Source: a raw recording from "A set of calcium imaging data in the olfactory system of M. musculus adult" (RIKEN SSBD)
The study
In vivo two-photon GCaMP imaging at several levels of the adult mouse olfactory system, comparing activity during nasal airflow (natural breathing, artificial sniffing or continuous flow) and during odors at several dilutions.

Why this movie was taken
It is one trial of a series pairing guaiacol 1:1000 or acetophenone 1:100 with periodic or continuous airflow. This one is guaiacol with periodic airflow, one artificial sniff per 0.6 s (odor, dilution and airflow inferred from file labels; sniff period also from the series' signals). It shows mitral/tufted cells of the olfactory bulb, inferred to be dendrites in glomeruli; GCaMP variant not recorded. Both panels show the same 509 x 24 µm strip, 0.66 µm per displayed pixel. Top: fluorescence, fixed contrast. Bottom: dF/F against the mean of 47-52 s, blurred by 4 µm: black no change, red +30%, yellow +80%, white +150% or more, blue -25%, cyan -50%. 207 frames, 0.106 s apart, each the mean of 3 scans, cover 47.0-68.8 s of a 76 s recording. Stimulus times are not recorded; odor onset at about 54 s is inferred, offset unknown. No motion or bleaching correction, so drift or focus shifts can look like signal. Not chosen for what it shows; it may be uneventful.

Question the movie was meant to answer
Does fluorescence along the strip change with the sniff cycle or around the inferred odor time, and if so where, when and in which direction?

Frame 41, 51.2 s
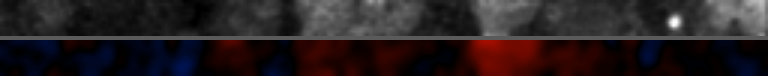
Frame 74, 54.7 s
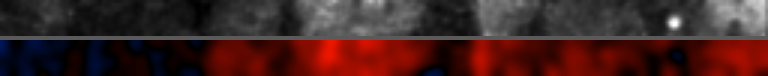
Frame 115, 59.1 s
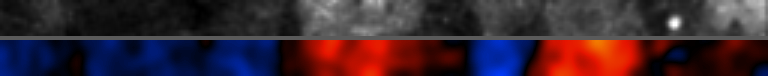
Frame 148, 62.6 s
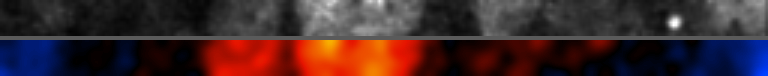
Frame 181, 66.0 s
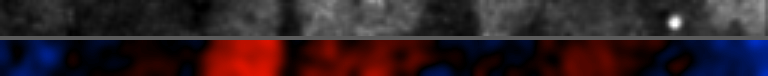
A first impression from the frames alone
One sniff of excitation, then suppression below the airflow trough next to a strongly excited neighbour. Seen: the narrow glomerulus is clearly below its mean at 55.7, 56.3, 58.1 and 59.4 s while the adjoining broad one is at +40 to +100%, with a sharp oblique border between them. The earlier trace gives about +50% at 55.25 s, before the suppression. Its low values (near -28%) lie below its usual pre-odor trough (about -20%), and it returns to or above its mean only around 62.6 s, more than a second after the broad drive ends. Inference: loss of the sniff response alone would leave it near its trough, so some baseline activity or residual calcium is probably removed as well. Excitation before suppression fits recruited interglomerular inhibition, but a transient sensory response followed by receptor block or adaptation would look similar.

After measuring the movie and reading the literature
Excited by the first odor sniff, then suppressed
In three of three guaiacol trials from one imaged field in a mouse, one small smell-processing unit responded at odor onset and then stayed below its resting level for about seven seconds, outlasting the response of the unit beside it; what causes the drop is untested.

What decides the cause could not be tested here: no recording of sensory terminals, no receptor block, no dilution series and no odor-free trial. What follows is one glomerulus in one field.

The sequence itself is real, in 3 of 3 guaiacol trials. Before odor, the calcium signal of the narrow glomerulus swings by about 35% with each artificial sniff. At odor onset it rises by 34 to 70%, about one frame after its broad neighbor, then declines over three or four sniffs to a mean of -12 to -19%. In the main movie its troughs reach -28%, below every pre-odor trough. Motion, bleaching, blur and light from the neighbor do not explain it. Pooling of many dendrites might: the excited and the suppressed cells need not be the same.

The first reader inferred that baseline activity or residual calcium is removed. The continuous-airflow trial supports this, since almost no sniff rhythm existed there to lose. The stated premise was wrong, however: with periodic airflow the rhythm is reduced, not lost, keeping about 55-70% of its amplitude after allowance for bleed. Peaks return above zero at 62.6 s as reported, but the cycle mean recovers more slowly. Half recovery comes 1.8-3.7 s after the broad drive stops.

Inhibition from the broad neighbor is possible but not established. In favor of inhibition of some origin, two other regions dip in all three guaiacol trials without clear prior excitation, and the strongly excited broad glomerulus is not suppressed afterward. Against that neighbor as the source, suppression outlasts it and is not deeper when it is stronger. In favor of the glomerulus's own input desensitizing, acetophenone excites it above +100%, then depresses it to about -40% in 3 of 3 trials while the broad neighbor is depressed too; its rhythm disappears in the 2 periodic trials. Across regions, a larger first response predicts a lower later level in acetophenone, but not consistently in guaiacol, and the narrow glomerulus is lowest where its own onset response was smallest. These facts leave inhibition (42%) and desensitization (38%) nearly level, and the two odors may act differently.

The source paper could not be read. The nearest paper opened describes output glomeruli that rise to a first odor presentation and are suppressed to later ones, with suppression rare at the input. Suppression that grows with excitation in the field and basal airflow-driven activity that odors may reduce are also in print. What remains is the course over successive sniffs within one pulse: a repeatable example of a known kind.

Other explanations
1. Desensitization of its own sensory input, about 38% (lowered, after a check went partly against it). For: slow recovery, half time 1.8-3.7 s after broad stops in guaiacol; acetophenone gives excitation then a deeper, lasting low in the left, narrow and broad glomeruli, 3 of 3 trials; across the 8 regions the larger first response goes with the lower post-odor level (rho -0.67, -0.69, -0.86). Against: the same correlation in guaiacol is weak or reversed (-0.36, -0.55, +0.20), and for the odor period positive (+0.60, +0.38, +0.67); broad is strongly excited without after-suppression; narrow is deepest where its onset peak is smallest (+34, -19); rhythm survives in guaiacol.
2. The broad neighbor specifically as the source: a subset of bulb inhibition, not established. The reader's refuter (persistence without broad) is met in time for guaiacol and, for acetophenone, where the mechanism may differ. The central glomerulus's off-response falls as narrow recovers (r -0.57 to -0.68), two slow trends, weak.
3. Receptor inhibition or block after an onset effect, about 12%. For: tonic drop in continuous flow. Against: onset peaks of +34 to +70%.
4. Motion, bleaching, bleed or display, under 5%. Mixed cell populations pooled in the glomerulus are compatible with all.

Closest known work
Nearest opened: PMC8474650, input and mitral/tufted output imaged together; 18/500 output measurements rose to a first odor presentation and were suppressed to later ones, 9/500 were suppressed; 2/103 inputs suppressed. Same: rise then suppression in output glomeruli. Differs: repeated odor pulses. Left as new: only the sequence over sniffs within one pulse, in both airflow modes.
PMC11908152 (opened): suppressed and non-monotonic output glomeruli; suppression correlates with excitation in the field. Differs: awake, dilution series.
PMC6597857 (opened): suppression linked to artificial inhalation, also clean air. Differs: brief.
PMC13116878 (opened): basal glomerular activity driven partly by airflow, permitting graded decreases to odor.
PMC6367436 (opened): inhibition rate about constant with distance up to 1 mm.
PMC7335155 (opened): antagonism in sensory neurons.
PMC6474342 and PMC6666444 could not be opened.

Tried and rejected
Bleed as the source of the onset rise: rejected (plateau). Bleed as the whole surviving rhythm: rejected, but it may be part. Focus or lateral shift: rejected; my earlier 1-2 px spot shift in acetophenone came from an intensity centroid contaminated by nearby signal, a Gaussian fit gives at most 0.3 px in x. Scaling of suppression with broad: no support, n=3. Adaptation as a general rule across regions: holds in acetophenone, fails in guaiacol. Full loss of the sniff response in guaiacol: not true. Acetophenone rhythm loss in 3 of 3: narrowed to 2 of 2, as 89 had continuous flow.

